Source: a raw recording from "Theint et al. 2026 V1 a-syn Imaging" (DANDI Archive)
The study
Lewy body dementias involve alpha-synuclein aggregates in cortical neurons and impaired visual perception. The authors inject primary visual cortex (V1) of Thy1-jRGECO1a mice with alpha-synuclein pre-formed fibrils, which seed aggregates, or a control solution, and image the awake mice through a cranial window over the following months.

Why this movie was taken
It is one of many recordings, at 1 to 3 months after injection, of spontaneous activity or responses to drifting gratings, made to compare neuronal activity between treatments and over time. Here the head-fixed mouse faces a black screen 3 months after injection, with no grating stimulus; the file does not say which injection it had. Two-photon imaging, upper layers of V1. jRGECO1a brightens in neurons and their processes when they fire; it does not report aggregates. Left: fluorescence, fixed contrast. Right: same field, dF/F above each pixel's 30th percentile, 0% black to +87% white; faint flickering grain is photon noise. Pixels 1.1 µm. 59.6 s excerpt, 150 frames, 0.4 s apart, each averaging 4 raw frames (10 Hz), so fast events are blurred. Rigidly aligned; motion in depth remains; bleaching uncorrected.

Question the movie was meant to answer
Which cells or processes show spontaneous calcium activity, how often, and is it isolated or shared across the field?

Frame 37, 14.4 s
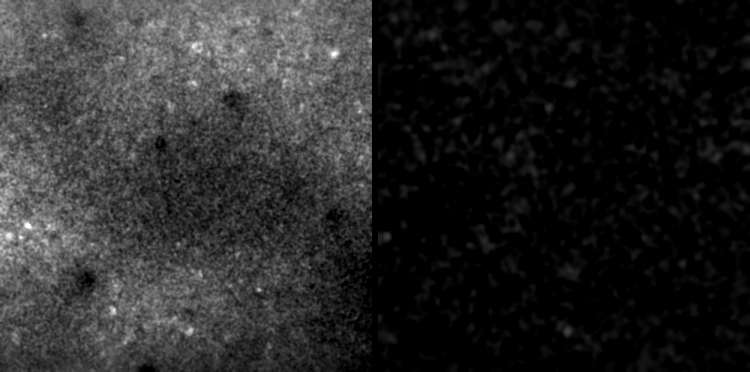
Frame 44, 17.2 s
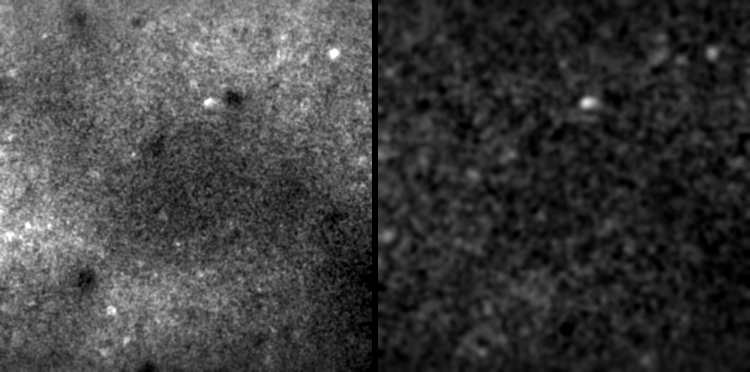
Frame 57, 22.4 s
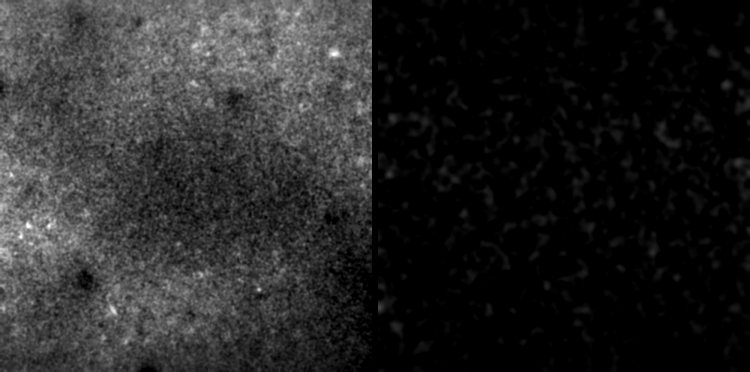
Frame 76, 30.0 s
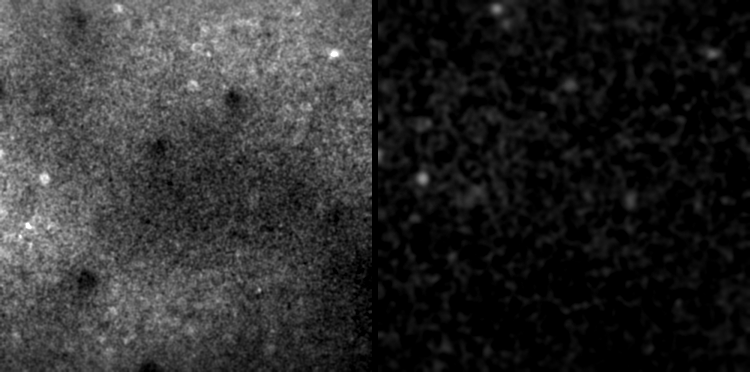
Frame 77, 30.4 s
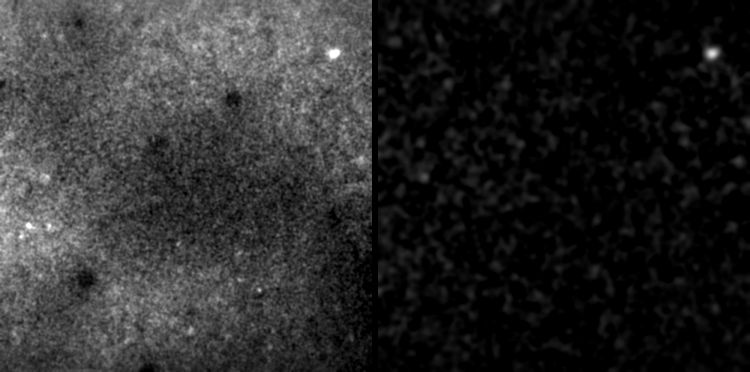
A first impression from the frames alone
Abrupt field-wide neuropil silences with one-frame rebounds, recurring irregularly through the minute. Seen: neuropil falls below its usual level nearly everywhere, with almost no active somata, at about 7.6-8.4, 22.4, 25, 35.6-36.4, 42, 51.6, 55.6-56 and 58.0 s. At 8.8 and 36.8 s it returns within one 0.4 s frame. The fixed fluorescent points and vessels stay visible. Known: jRGECO1a clears fast enough to follow a pause in firing. Inference: these look like brief network down-states in a nominally awake mouse, and they seem more frequent in the last 10 s. They could reflect drowsiness, quiet wakefulness or altered excitability. The treatment is unknown, so no link to synuclein can be drawn. Small depth shifts or blood absorption are not fully excluded.

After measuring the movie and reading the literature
Shared background dips are ordinary ongoing cortical activity
The background glow of visual cortex briefly dips across the whole picture while few cells fire; the dips are probably real shared nerve activity, but they look like the low points of a continuous up-and-down fluctuation present in all six movies checked, not separate shut-downs.

No electrical recording, inert reference or depth stack exists for this file, so the cause of the dips cannot be proven. What can be seen is this. Away from active cells the background glow falls 6-14% below its median at 8 of 8 listed times, deepest at 36.0 s, and twice returns with a jump of more than 12% in one 0.4 s frame. Nearly every tile takes part. At 7 of the 8 troughs at most one of 105 cells is active in any frame; the one at 56 s keeps two or three.

An instrument artefact is the main worry, since the change is roughly proportional to brightness. Against it, bright fixed spots do not scale with the field as a group in 6 of 6 movies (here -0.40+/-0.06 over 111 spots; an imposed gain gave +0.94). Single spots are too noisy to decide, and the negative slope is unexplained. Vessel cores change less than their surround in 5 of 5. Cell events follow the field signal after it is divided out in 5 of 6 movies, failing in the grating movie. That movie's signal does lock to the 4 s stimulus cycle, though monitor light is not excluded. Image detail is kept in troughs (0.63 versus 0.64), whereas a 2-pixel blur would lower it to 0.53. A neural origin is likely, about 80%.

Separate 'silences' or down-states are not supported. Troughs number 9 and peaks 11, with mirror-image shapes; spectrum-matched random traces have as many troughs in 91% of cases. The tails are somewhat heavier than random (p = 0.037), which speaks for distinct events, and skew is borderline. Cells are not silent in 13 of 18 low frames here, and in three other movies no low frame lacks active cells. The crowding in the last ten seconds is within chance (3 of 9, p = 0.18).

Averaging four raw frames blurs the dips and hides their true speed; it could hide brief motion but is unlikely to create field-wide changes lasting one to three averaged frames. The dF/F panel exaggerates them, because it cuts everything below each pixel's 30th percentile to black; the measurements use the fluorescence panel. One minute per session is too short to compare rates. The fluctuation is in 5 of 5 other movies; six movies from four mice is as wide as this goes.

The source paper could not be opened. The nearest work opened, PMC5519560, already reports neuropil changes coherent over at least 200 um in mouse V1, in quiet wakefulness too. Real, probably neural, and ordinary.

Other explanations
1. Laser power or detector gain (about 6%). For: change roughly proportional to brightness (tile slope 1.07, intercept -0.03); partial texture scaling. Against: group spot slopes in 6 of 6 movies, 5 of 5 vessels, cell events after division, and a reproducible second spatial pattern (8% of variance; split-half 0.84). Noise variance slope 1.10 rather than 2 speaks against detector gain only.
2. Depth or lateral motion (about 6%). For: depth is uncorrected. Against: template correlation 0.63 in low frames versus 0.64; artificially blurring the fixed structure by 1, 2, 3 px gives 0.60, 0.53, 0.43, so moderate defocus would be seen; residual shift 0.28 versus 0.22 px. Blur only imitates a depth shift; small shifts and brief within-average motion remain possible.
3. Haemodynamic absorption (about 3%): too slow for 12-14% in 0.4 s (established knowledge, not tested).
4. Additive light or offset (about 3%): intercept near zero here.
5. Discrete down-states (a sub-reading of the neural explanation, about 12%). For: troughs to -14%, few active cells, heavy tails (p = 0.037). Against: symmetric peaks, no clear excess skew, no surplus of troughs, cells remaining active in 13 of 18 low frames.
6. Synuclein effect: untestable, treatment unknown.

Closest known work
Nearest: PMC5519560 (passages opened), two-photon neuropil in mouse V1 layer 2/3. Same: neuropil driven by gratings; stimulus-independent neuropil changes highly coherent to at least 200 um, also in quiet wakefulness; cites Kerr 2005 for spontaneous neuropil following the ECoG. Differs: OGB/GCaMP6s, correlations during stimulation, no trough counts. Left as new: only the description of single troughs with a faster red indicator.
PMC9950142 (passages opened): neuropil calcium in Thy1-GCaMP6f follows LFP slow oscillations; Up/Down states. Differs: anaesthetised, somatosensory.
PMC5955878 (passages opened): V1 neuropil and most cells suppressed in absence seizures in awake stargazer mice. Differs: epileptic mutant with EEG.
PMC8643497 (passages opened): fibril-seeded mice, awake S1, raised activity. Differs: no neuropil silences in the passages read.
PMC6181368 (passages opened): Thy1-jRGECO1a kinetics and lysosomal accumulation.

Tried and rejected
Raster timing (top versus bottom row lag): within about 0.02 s, not informative. First spot test gave no output and was redone. Texture gain slope 0.67 is ambiguous. Grating-locked brightness slope is not decisive. Crowding of troughs in the last 10 s rejected (p = 0.18). Near-absence of active cells as a general feature of troughs rejected.

